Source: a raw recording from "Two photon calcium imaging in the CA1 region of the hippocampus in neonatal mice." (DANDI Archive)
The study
The authors image hippocampal area CA1 by two-photon microscopy in unanaesthetised, head-fixed mouse pups 5 to 12 days old, in most sessions recording spontaneous movements too. They ask how pyramidal cell and inhibitory interneuron activity relates to the pup's own movements, and whether this changes with age.

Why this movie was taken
It is one of many recordings of spontaneous activity in the collection, and was not chosen for what it shows, so it may be uneventful. The pup is wild-type (SWISS), postnatal day 10; no stimulus is given. GCaMP6s was delivered by AAV (Syn promoter) into the ventricle at birth and is expressed in both pyramidal cells and interneurons, with no marker here to tell them apart. The single grey panel shows fluorescence in the pyramidal cell layer; brightening reports calcium rises. The clip runs 0 to 59.7 s in 169 frames, about 0.36 s apart, each averaging 3 raw frames (1808-2314 of 12500). Pixels are nominally 1 µm after 2x enlargement. The authors corrected motion; edges were trimmed and light smoothing applied. Contrast is fixed within the clip (gamma 0.8), but set separately for each movie. Body movements can shift the focal plane, and no movement times are available. The view may be rotated or mirrored.

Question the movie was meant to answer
Which cells, if any, change in fluorescence during spontaneous behaviour, when and where, and are any changes shared between cells?

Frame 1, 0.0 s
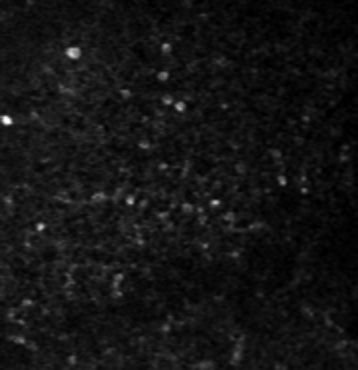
The pyramidal layer of CA1 in this ten-day-old pup is mostly quiet at this instant, with a few dozen compact cell bodies standing out from a dim weave of neighbouring somata and neuropil. Pyramidal cells pack this layer and send hippocampal output, while scattered GABAergic interneurons contact them and restrain or time their firing. When a neuron fires, calcium enters through voltage-gated channels and binds GCaMP6s, whose slow decay stretches a brief burst into a signal lasting a second or more. In other work, pups' twitches often precede shared CA1 bursts in the first postnatal week, a link thought to weaken as perisomatic inhibition matures. Maturing inhibition need not end shared firing, however: one in vivo study finds that CA1 spends most time in network bursts at days 10 to 12 (PMC9762703). So the recording asks whether cells fire together, singly or hardly at all.

One frame cannot separate activity from expression. The brightest round somata, one large and isolated, another at the left margin of the imaged field, may be firing, or may simply hold more indicator or resting calcium; cells that stay bright throughout would favour the latter. Short, thin bright stretches among the somata are probably neurites crossing the plane. Neither shape nor brightness identifies interneurons here, and no field-wide event is evident in this one frame.

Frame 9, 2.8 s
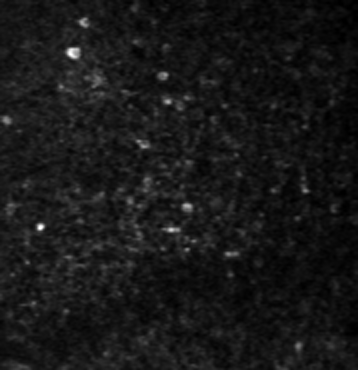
Individual CA1 neurons take turns at first, then activity begins to rise across the whole layer. The soma at the left margin dims steadily over about 2 s while keeping its place and outline, as do several in the central band and upper field; these probably fired just before or at the clip's start, and their GCaMP6s signal is now decaying. The left-margin cell's brightness was therefore not simply high indicator expression, whereas the large isolated soma brightens gradually from about 1.4 s, so it too is probably responding to calcium.

Until about 2 s other cells rise singly: a small round soma left of the central band by 0.7 to 1.1 s, then a central one by 1.4 to 1.8 s. From 2.1 to 2.8 s the pattern changes. A soma in the band, a flattened profile just below it, a soma near the large isolated cell and scattered others rise close together, while the dim neuropil and packed somata brighten nearly everywhere, to about a quarter above their starting level. Because the left-margin cell keeps dimming, this is not a brighter image overall. It looks like the start of weak, widely shared activity.

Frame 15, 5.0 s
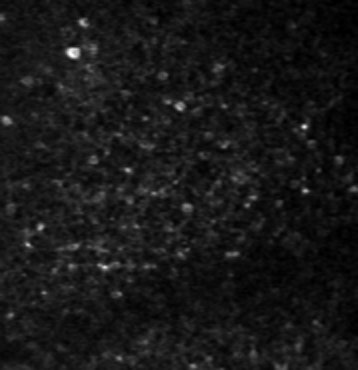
CA1 undergoes a weak but layer-wide rise in calcium. The diffuse signal from packed somata and neuropil peaks at 3.2 to 3.9 s, almost half above its level at 1.8 s, and nearly every part of the field takes part, most strongly beside the large isolated cell and in the central and lower bands. Small profiles start to rise in the same few seconds at a rate above chance. The left-margin soma and an upper-central soma keep dimming, so a general brightening of the image cannot explain it, and the slow fall that follows suits GCaMP6s better than refocusing. Shared input to many cells, each firing little, is the likely cause; spikes and synaptic activity in unresolved neurites could both contribute.

Some cells stand out. A row of lower profiles and a soma just below them appear from 3.2 s, a compact cell toward the dimmer flank brightens around 4.3 s, and an upper-central soma climbs by 4.6 to 5.0 s while its close neighbour dims. The small round soma left of the central band fades, as its earlier burst is cleared. The large isolated soma is brighter than at the start, so part of its signal depends on calcium.

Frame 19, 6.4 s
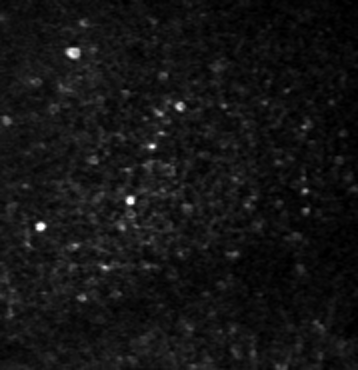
A few CA1 neurons fire strongly but separately as the layer-wide rise ebbs. The upper-central soma that was climbing peaks at 5.3 to 5.7 s and then starts to decay. In the central band, a soma that was barely visible begins to brighten at 5.7 s and becomes intense by 6.0 s. Another compact soma toward the left flank stays moderately lit until 5.7 s, begins to rise at 6.0 s and is intense by 6.4 s. Each steep rise probably reflects a burst of spikes, because calcium from closely spaced spikes adds up on slow GCaMP6s. These somata hold their positions while many nearby cells barely change, so a focal shift is an unlikely cause.

The central soma has some company: a small profile above it brightens from 5.3 s, while a faint ring-shaped neighbour just below and dim outlines nearby emerge at 5.7 to 6.0 s. The rings fit indicator largely excluded from nuclei. Shared input could recruit this loose local group, but the weaker profiles might also be entering focus. Elsewhere, the soma above the large isolated cell decays, part of the lower row fades and the diffuse signal falls by about a fifth, so these strong bursts are not part of a renewed field-wide rise.

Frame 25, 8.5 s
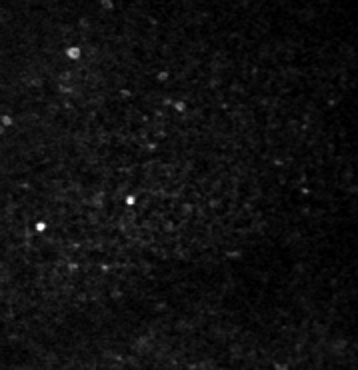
CA1 is settling into a quieter state: the layer-wide rise is being cleared together, and few cells replace it. The diffuse signal falls by about a quarter during this interval, along with the small profile above the intense central soma, the upper-central soma and the faint rings around the central soma. This smooth decline over seconds in fixed profiles fits GCaMP6s decay after shared activity, although a slow focal drift could contribute to the broad dimming.

The two strongly active somata remain intense, the central one starting to dim only by about 8.2 s. They probably had larger calcium loads or kept spiking, but display saturation could hide early decay. The large isolated soma loses about a third of its brightness, revealing a darker, probably nuclear centre, so much of its earlier brightness was calcium-dependent rather than purely expression.

The few arrivals are weak and scattered: a soma at the upper margin from 6.8 s, a faint ring near the large cell and a profile in the lower row. They give no sign of a new shared event.

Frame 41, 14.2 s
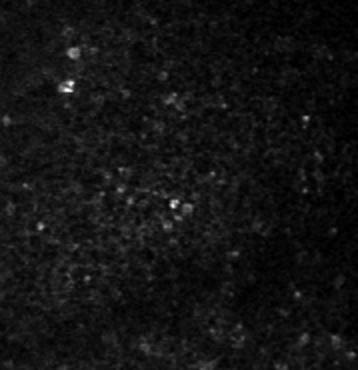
CA1 activity passes from the two strongly active neurons to other cells, and by the end firing is more widespread but still patchy. The central soma, already dimming as the interval opens, is faint by 11.4 s, while the left-flank soma falls more gradually until 14.2 s. Both keep their positions, so calcium is probably being cleared after their bursts; the slower fall could reflect a larger load or continued spiking.

A soma further along the central band rises by 10.3 s, sags by 12.4 s, then brightens again at 14.2 s, suggesting two bouts of firing. Its immediate neighbour and two profiles below strengthen around 13.1 to 14.2 s, which fits shared local input. A weak profile below the large isolated cell also intensifies from 13.1 s; its split shape could be one soma around a dark nucleus or two overlapping cells.

A beaded line at 12.4 s and a branched profile from 11.4 s are probably neurites. Diffuse signal recovers slowly across much of the field, to about a third above the lull at 8.5 s, so background activity builds gradually rather than in one abrupt burst.

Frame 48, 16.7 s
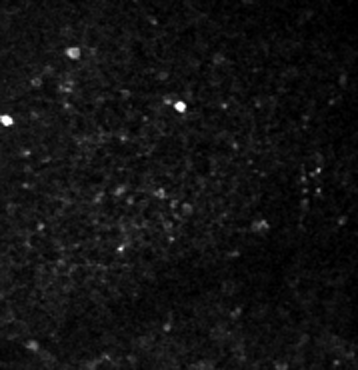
Two well-separated CA1 neurons fire strongly within about half a second of each other, while most of the layer stays dim. The soma at the left margin brightens modestly by 15.6 s and is intense by 16.0 s. An upper-central soma rises by 16.0 s and is intense by 16.3 s, just after its neighbour's own smaller rise at 15.3 s. Both remain bright, which fits summed calcium from spike bursts, but one near-coincidence cannot distinguish shared input from chance.

The image blurs abruptly at 15.3 to 15.6 s and is sharp again by 16.3 s, so the pup probably moved just as this pair began to fire. The two somata stay bright after sharpness returns, so they were not merely brought into focus, but whether movement drove them cannot be told without movement records.

Earlier activity is ending: the split profile below the large isolated cell fades smoothly over about 2 s, and the central-band soma that had fired again fades as another just above it brightens by 14.9 s, then weakens. Around the blur, small profiles, a faint ring and a cluster of puncta on the dimmer flank appear as the lower-flank group fades; a focal shift probably contributes to that swap.

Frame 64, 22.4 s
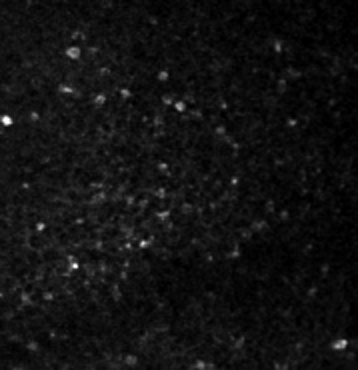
CA1 passes from a few strongly active cells to weaker activity spread over more neurons, the broadest recruitment since about 14 s. The left-margin soma stays intense, with only a slight decline from about 21 s, so the near-coincident pair now diverges: the upper-central soma holds until about 19.5 s, then decays by 21.3 to 22.4 s. Its partner probably had a larger calcium load or kept spiking.

New cells first join singly: a soma beside the left-margin cell by 17.8 s, then one above the upper-central soma by 18.5 s. A central soma climbs from 19.5 s and levels off by 21.0 s. Arrivals then cluster: two profiles below it by 21.0 to 21.3 s, and by 22.4 s several upper-field somata, a lower-left profile and a cell near the far lower corner have risen. Staggered onsets over about 2 s suggest loosely shared drive rather than one synchronous burst.

The flank puncta fade and small lower profiles swap places, so a slight focal shift may add to this, although the large isolated cell keeps its outline.

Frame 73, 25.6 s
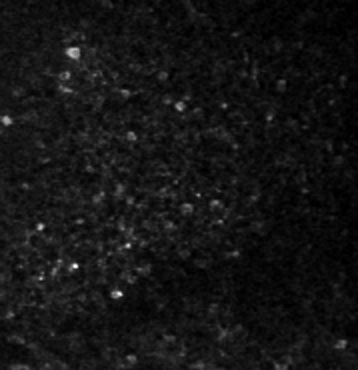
The loose recruitment seen at 22.4 s fades first, and then CA1 begins a second gradual, layer-wide rise. The central soma and the profiles below it dim by 24.2 s, and the left-margin soma, which had only begun to weaken, now falls clearly.

Among the new arrivals, a soma toward the dimmer flank is faint at 23.5 s, peaks at 23.8 to 24.2 s and weakens to a ring by 24.9 to 25.6 s, suggesting a brief burst. A soma at the lower edge of the dense band instead climbs from 24.5 s and stays bright, as if its spiking outlasts the first rise. A small lower-left profile dims until 24.5 s, then strengthens by 25.2 s, possibly a second bout.

From 24.5 s diffuse signal climbs across most of the field, to more than a fifth above its level at 22.4 s by 25.6 s, and a ring below the large isolated cell, a central soma, lower-left puncta and thin neurite-like segments appear with it. Onsets of small profiles crowd together more than chance predicts. This is probably weak shared activity of many cells and their processes, with at most a small contribution from focal movement.

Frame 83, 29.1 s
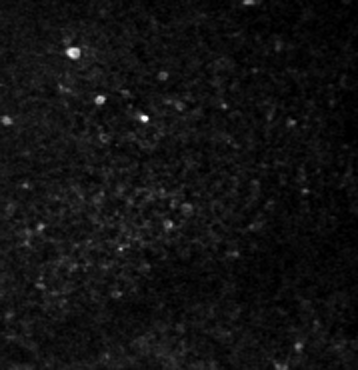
CA1's second layer-wide rise peaks and ebbs, leaving a few strong, staggered responses. Diffuse signal crests at about 26.3 s, around 40% above its level at 24.2 s and in nearly every part of the field, then falls by a quarter by 29.1 s. That smooth rise and slower fall fit shared, weak calcium activity decaying on GCaMP6s. The ring, puncta and thin segments lit since 25.6 s fade with it, as does the lower-edge soma, whose spiking has probably stopped.

A split profile in the central band rises by 26.3 s and then decays. The soma just below it is only a weak ring until 26.7 s, brightens by 27.4 s and is dimming by 29.1 s, so these neighbours take turns, perhaps under loosely shared local input.

Nearer the large isolated cell, one soma lights abruptly by 27.4 s and starts to weaken by 29.1 s. A smaller one further into the layer is still dark at 27.7 s but intense by 28.1 s. These steep, isolated rises come after the shared crest and have steady neighbours, so separate spike bursts explain them better than refocusing. The large cell itself brightens over the interval, so it is probably active too.

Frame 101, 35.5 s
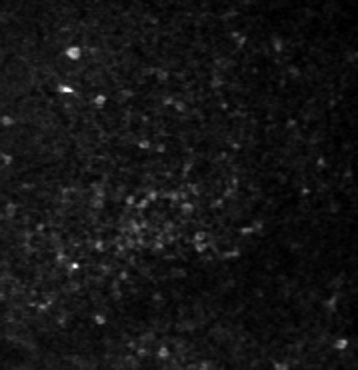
CA1 moves from isolated firing to a third shared rise, strongest in the dense central band and weaker elsewhere. At first, single responses dominate: the small intense soma decays smoothly until almost gone by 34.5 s, consistent with calcium clearance after one burst. The soma nearer the large isolated cell dims until 32.0 s, then rebounds at 32.3 s and peaks again at 33.8 s, suggesting a second bout. Beside the large cell, one small profile appears by 31.3 s and another just beyond it by 32.0 s; both are nearly gone by 35.5 s. They could be two small cells or parts of one process.

An elongated profile below the large cell strengthens from 32.3 s to intense by 34.5 to 34.8 s. Several band somata brighten at 34.5 s, and more join by 35.5 s, including rings toward the dimmer flank, while diffuse signal climbs by more than a quarter from its low at 33.4 s and is still rising. This staggered build-up suggests broadly shared drive that recruits the dense band most. The large cell keeps its outline, but the newly visible thin segments and scattered lower profiles mean a slight focal shift may contribute.

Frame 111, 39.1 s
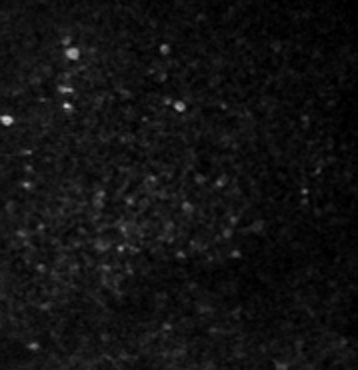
CA1's third shared rise spreads across the layer before it subsides, and firing then returns to separate cells. Diffuse signal peaks at about 36.6 s, some 40% above its low at 33.4 s and in almost every part of the field, with the dense band brightest; it falls by about a quarter by 39.1 s as calcium is cleared. Individual band somata and rings fade within it, though one outlasts the others, and another nearby rises by 37.3 s.

The clearest exchange is between two upper-central neighbours: one is bright from 36.2 s and decays by 38.4 s, then the other rises from 38.7 s. Their opposite changes at fixed positions fit separate spike bursts, and a lag of over 2 s argues against synchronous drive. Another upper-field soma rises by 38.0 s. The left-margin soma begins at 38.4 to 38.7 s, just ahead of the rising upper-central cell, the same cell it fired with at 16 s.

The elongated profile below the large isolated cell rebrightens at 38.0 s and dims again at 39.1 s, suggesting a second bout. Sharpness becomes unsteady from 38.4 s, so the pup may be moving, and scattered small spots and bars on both flanks may partly be tissue shifting through focus.

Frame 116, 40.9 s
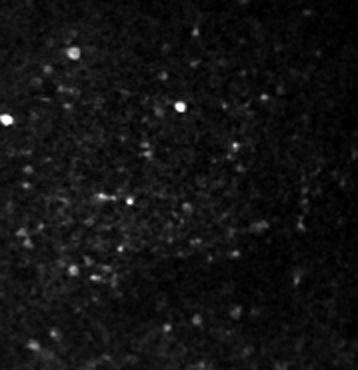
CA1 recruits scattered neurons across much of the layer, with onsets staggered over about 1.5 s, so this looks like loosely shared drive rather than a synchronous burst. Unlike the earlier layer-wide rises, the diffuse signal stays level while single somata become intense. The left-margin and upper-central somata both intensify from 39.1 to 39.4 s and stay bright, probably through summed calcium from several spikes. This is the same pair that rose nearly together at 16 s, which hints at shared input, but two coincidences cannot establish it.

A compact central-band soma jumps by 39.4 s and stays intense. Several lower-field somata emerge by 39.8 s, a profile at the band's lower edge follows at 40.2 s, and another soma beside it is clear by 40.9 s. Meanwhile the elongated profile below the large isolated cell and the smaller one beneath it decay.

Beside the compact soma, a profile with a thin extension waxes and wanes, and a beaded line strengthens on the dimmer flank; both are probably neurites. Their appearance, with sharpness varying from frame to frame, suggests some tissue movement, but the rising somata hold their positions.

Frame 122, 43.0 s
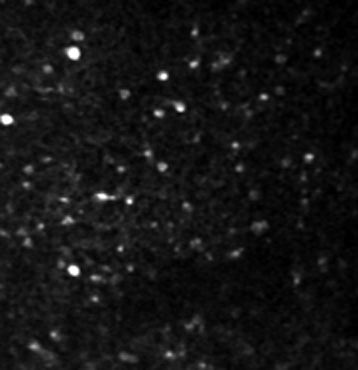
CA1 recruitment broadens: neurons across the field join one after another over about 2 s, too many to be chance overlap but without a single synchronous onset. As the upper-central soma begins to decay from 41.9 s, its neighbour, already emerging at 40.9 s, strengthens. A soma further up is clear by 41.6 s, and another between them climbs from 41.9 s to intense by 43.0 s. A soma below the pair appears at 42.3 s, then one on the dimmer flank by 42.6 s. This sequence fits loosely shared drive that different cells reach threshold on at different times. Diffuse signal hardly rises, so strong firing in selected cells, rather than weak activity in all, accounts for it.

A lower-left soma, rising since 40.9 s, is intense by 41.2 s and stays so, while the left-margin cell remains bright. The large isolated cell climbs steadily until its dark centre fills in by about 42.6 s, and a soma just above it emerges by 42.3 s. It is probably firing, so its brightness cannot serve as a reference for focus.

In the lower field, several somata fade and differently placed profiles appear by 43.0 s, so a slight focal shift probably contributes there.

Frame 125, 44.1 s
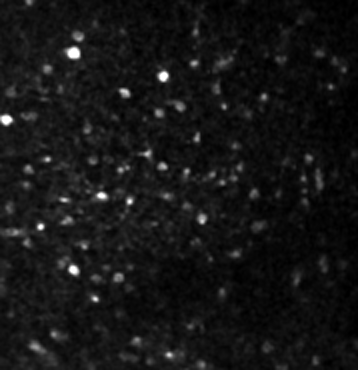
CA1 reaches its widest somatic activity so far, because newly firing cells add to those still bright. Two upper-central somata strengthen together, one already intense and the other climbing in place from 43.0 s. The left-flank soma jumps at 44.1 s, and a round soma below the central row is faint at 43.7 s and clear by 44.1 s. Their fixed outlines and continued brightening fit firing better than refocusing. The left-margin and large isolated somata remain intense and the lower-left soma nearly so, through continued spiking or slow GCaMP6s decay. Another upper-central soma fades to reveal a thin, curved process, consistent with calcium clearance. Onsets remain staggered, so this is sustained shared recruitment rather than a synchronous burst.

A slight focal shift probably adds some profiles. From 43.7 s, a row of small spots emerges across the central band toward the dimmer flank, with an elongated flank profile and a streak at the left margin. A central profile changes from a spot with a downward tail to a branched shape by 44.1 s, while the thin extension from a bright band soma disappears. These are probably neurites entering and leaving the plane, although shared dendritic or axonal activity could contribute.

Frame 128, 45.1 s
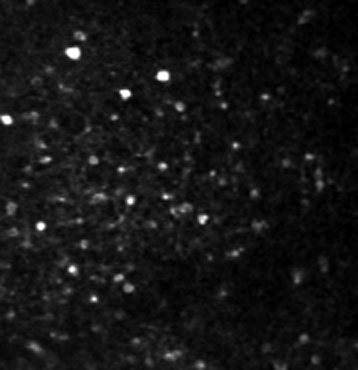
A few CA1 neurons keep firing more strongly while tissue moving through focus changes the smaller profiles around them. An upper-central soma, moderately lit at 44.1 s, brightens in place until intense at 45.1 s, which fits continued spiking adding calcium. The left-flank soma and the round soma below the central row also finish steep rises by 44.4 s and hold their brightness, and a soma in the lower field climbs steadily. The large isolated, left-margin and brightest upper-central somata stay intense.

By contrast, the branched central profile collapses by 44.4 s, the row of spots toward the dimmer flank thins out, and a bright band soma drops to a diffuse patch. Losses this abrupt are faster than GCaMP6s usually decays, and the whole image softens at 44.4 to 44.8 s, supporting the focal shift suspected at 44.1 s.

A soma below the upper-central group fades and a lower-left soma dims more gradually, probably clearing calcium. Paired rings in the central band emerge from 44.8 s, through weak co-activity or refocusing. The active cells are many and scattered, but they do not join in one synchronous rise.

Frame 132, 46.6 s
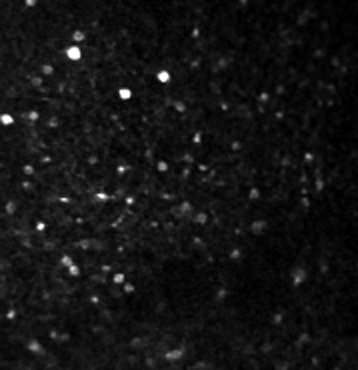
CA1 keeps a few strongly active neurons while, around them, individual cells exchange activity in small local groups. The sharpest new rise is a soma further down the left margin, which peaks at 45.8 s and is already decaying by 46.6 s, as after a brief burst. In the lower-left field, a soma touching an already lit one rises from a faint patch by 46.2 s to match it at 46.6 s, and a third, further into the layer, strengthens by 46.2 s as its own neighbour weakens slightly. These gradual changes in fixed outlines fit separate spiking, perhaps under weak shared drive, since contact alone does not make neighbours fire together. A soma at the band's lower edge dims steadily to a faint ring, consistent with calcium clearance, and the paired rings beside it weaken too.

In the central band, a diffuse profile becomes a compact, elongated bright one by 45.5 s, just as a spot further along drops; such abrupt swaps suggest continued focal movement. A short oblique segment, probably a neurite, sharpens and then breaks up. The four brightest somata stay intense, and no synchronous burst occurs.

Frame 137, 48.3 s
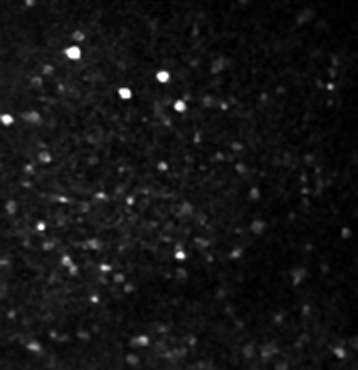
Several well-separated CA1 neurons fire within about a second while earlier responders decay, so the layer keeps turning over cell by cell. At the band's lower edge, a profile absent at 46.9 s appears faintly at 47.3 s, is bright and three-cornered by 47.6 s, and becomes compact and intense by 48.0 s. The corners may be a process leaving the soma, and the changing shape leaves some room for refocusing. A short, bar-like profile in the lower field climbs steadily from 47.3 s to bright by 48.3 s. The soma below the upper-central pair gives a cleaner rise: dim until 47.6 s, it climbs in place to intense by 48.3 s, probably another bout from the cell that faded near 45 s. A cell near the far lower corner begins to brighten with it.

Several lower-left somata dim gradually, consistent with calcium clearance, and a central spot fades too. The four brightest somata stay intense, through continued spiking or slow indicator decay. Small profiles change at the lower margin and dimmer flank, through weak activity or slight focal movement, as sharpness varies from frame to frame. The near-coincident rises allow shared drive but do not show it.

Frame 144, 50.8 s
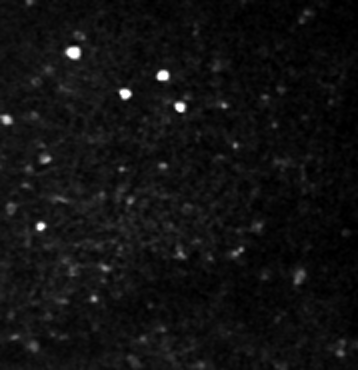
CA1 enters a lull: most recently active neurons in the lower field clear their calcium and few others replace them. The band's lower-edge soma, intense at 48.3 s, fades over about 2 s, a pace that fits GCaMP6s decay after a brief burst. As it dims, the three-cornered shape seen during its rise returns in the same place, so the active soma probably outshone an attached process or small neighbour; this makes refocusing a less likely cause of the rise. The touching lower-left somata and two faint round ones nearby also sink, mostly by 49.8 s. A cell near the far lower corner peaks at 48.7 s and then decays.

The left-margin soma begins its own slow decline from about 48.7 s and has lost roughly a third of its brightness by 50.8 s. The upper-central group and the large isolated soma stay intense, so the lull is selective rather than a layer-wide silencing, though saturation could hide decay in them. One soma on the lower dimmer flank brightens gradually, probably firing alone. A neurite-like segment and a nearby band profile brighten only at 50.1 s, too briefly for GCaMP6s, suggesting slight focal movement.

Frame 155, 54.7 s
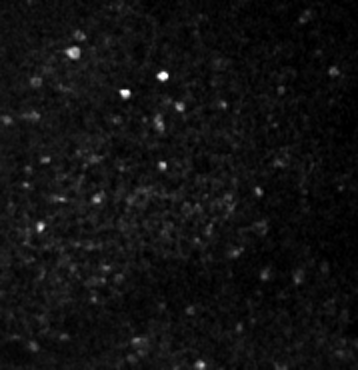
CA1's sustained responders now part ways, ending the long plateau in some while weak activity spreads to other cells. The large isolated soma dims steadily from about 52.2 s until its darker centre shows again, supporting the earlier view that it was active from about 42 s and not just rich in indicator. The left-margin soma continues to fade, and the lowest of the bright upper-central somata fades too, probably as spiking stops and calcium is cleared. The other two upper-central somata stay intense, so this is not a uniform loss of focus.

Just below the fading upper-central soma, a ring-shaped cell emerges at 51.5 s and is clear by 52.2 s; a second profile appears beneath it by 54.4 s. A central soma and one at the lower margin strengthen by 53.3 s, then small somata on the dimmer flank and in the central band by 54.0 s. The faint rings and mottled texture across the band at 54.7 s could be weak co-activity, or a slight focal shift, but the diffuse signal is almost unchanged, so no layer-wide rise occurs.

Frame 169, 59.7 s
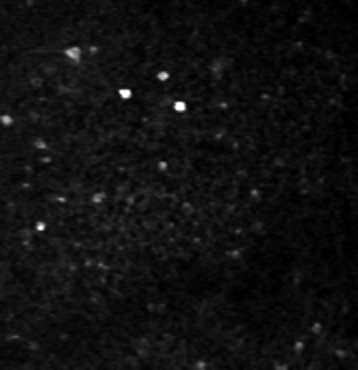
CA1 ends the minute with another quiet spell, broken by a nearly simultaneous rise in a few well-separated neurons. The faint rings and mottled texture across the band fade by 57.2 s, as do the ring-shaped cell and its companion below the upper-central group, without building into a layer-wide event.

The lowest member of the upper-central group dims until 56.5 s, then climbs in place from 57.2 s to intense by 59.0 s, probably a renewed spike burst. The left-margin soma recovers from 57.6 s, for the third time within half a second of this same cell. The other two upper-central somata, which had been sinking, recover slightly at 57.6 to 58.3 s; one then declines until its darker centre shows, while its neighbour stays intense. A soma further along the left flank emerges alongside them. Since diffuse signal stays low and other cells barely change, shared input to a small set is plausible, though chance and saturation leave room for doubt.

At 59.7 s, the large isolated cell changes outline and shows a thin line, possibly a process, as two lower-flank somata become clear; slight tissue movement may contribute.

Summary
CA1 pyramidal cells send hippocampal output, while interneurons restrain and time their firing. Spiking admits calcium, and GCaMP6s stretches each burst into a signal lasting seconds. Activity here has two layers. Weak, diffuse signal from packed somata and neuropil rises across nearly the whole field three times, cresting near 3.2, 26.3 and 36.6 s, each time about 40% above its starting level and falling over several seconds. On top of this, single somata fire strongly at different times: a central and a left-flank cell near 6 s, a left-margin and an upper-central cell together at 16 s, and loosely grouped cells near 22 s. The broadest somatic activity runs from about 39 to 49 s, peaking at 43 to 45 s, with many intense cells joining over seconds but little diffuse rise. The image is unsteady then, so the pup may have been moving. Most of the layer is quiet by 50.8 s. A few upper-field cells rise nearly together at 57 to 58 s.

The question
The movie answers this partly. Individual somata clearly change in place: the central and left-flank cells at 5.7 to 6.4 s, the left-margin and upper-central pair at 16.0 and 39 s, and an upper-central cell at 57.2 to 59.0 s. Changes are also shared: diffuse signal rises layer-wide near 3, 26 and 36 s, and onsets of small profiles crowd together more than chance predicts at 2.8 to 5, near 25.6, and 42 to 43.4 s. These shared events build over one to a few seconds; no synchronous flash of bright somata occurs. Another recording from this pup shows similar waves. Focal shifts leave some small profiles uncertain, notably near 15.3 to 16 and 44 to 45 s. Without movement times or an interneuron marker, the movie cannot show whether activity follows movement or which cell type is active.

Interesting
1. The left-margin soma and one upper-central soma may share input. All three rises of the first, near 16, 39 and 58 s, begin within half a second of a rise of the second, which also fires without it near 5 and 48 s. No time-shifted version of their traces matches as well, but the pair was picked afterwards, and about 1% of strong pairs correlate as highly. The image blurs or becomes unsteady at the first two events, so movement is a possible common cause. Confidence is low to moderate. Test the pair over the full recording against movement records.

2. Some upper-field neurons, including the large isolated cell, stay bright for roughly 10 s. This could reflect sustained spiking, poor calcium clearance or heavy indicator load; display saturation hides their true time course. The prolonged signal is fairly certain; its cause is not. Unsaturated traces with targeted electrical recording, plus an interneuron reporter, would help.

3. Diffuse waves and strong somatic firing are partly separate: the waves come with few intense cells, while the 39 to 49 s epoch has many intense cells and little wave. Among the strongest profiles, co-rising does not fall off with distance, which argues against purely local drive and resembles the nearly random recruitment into bursts reported at days 10 to 12 (PMC9762703). Neuropil signal mixes axons, dendrites and unfocused cells, so confidence is moderate for the waves and low for their origin. Soma-restricted indicator with movement tracking would test it.

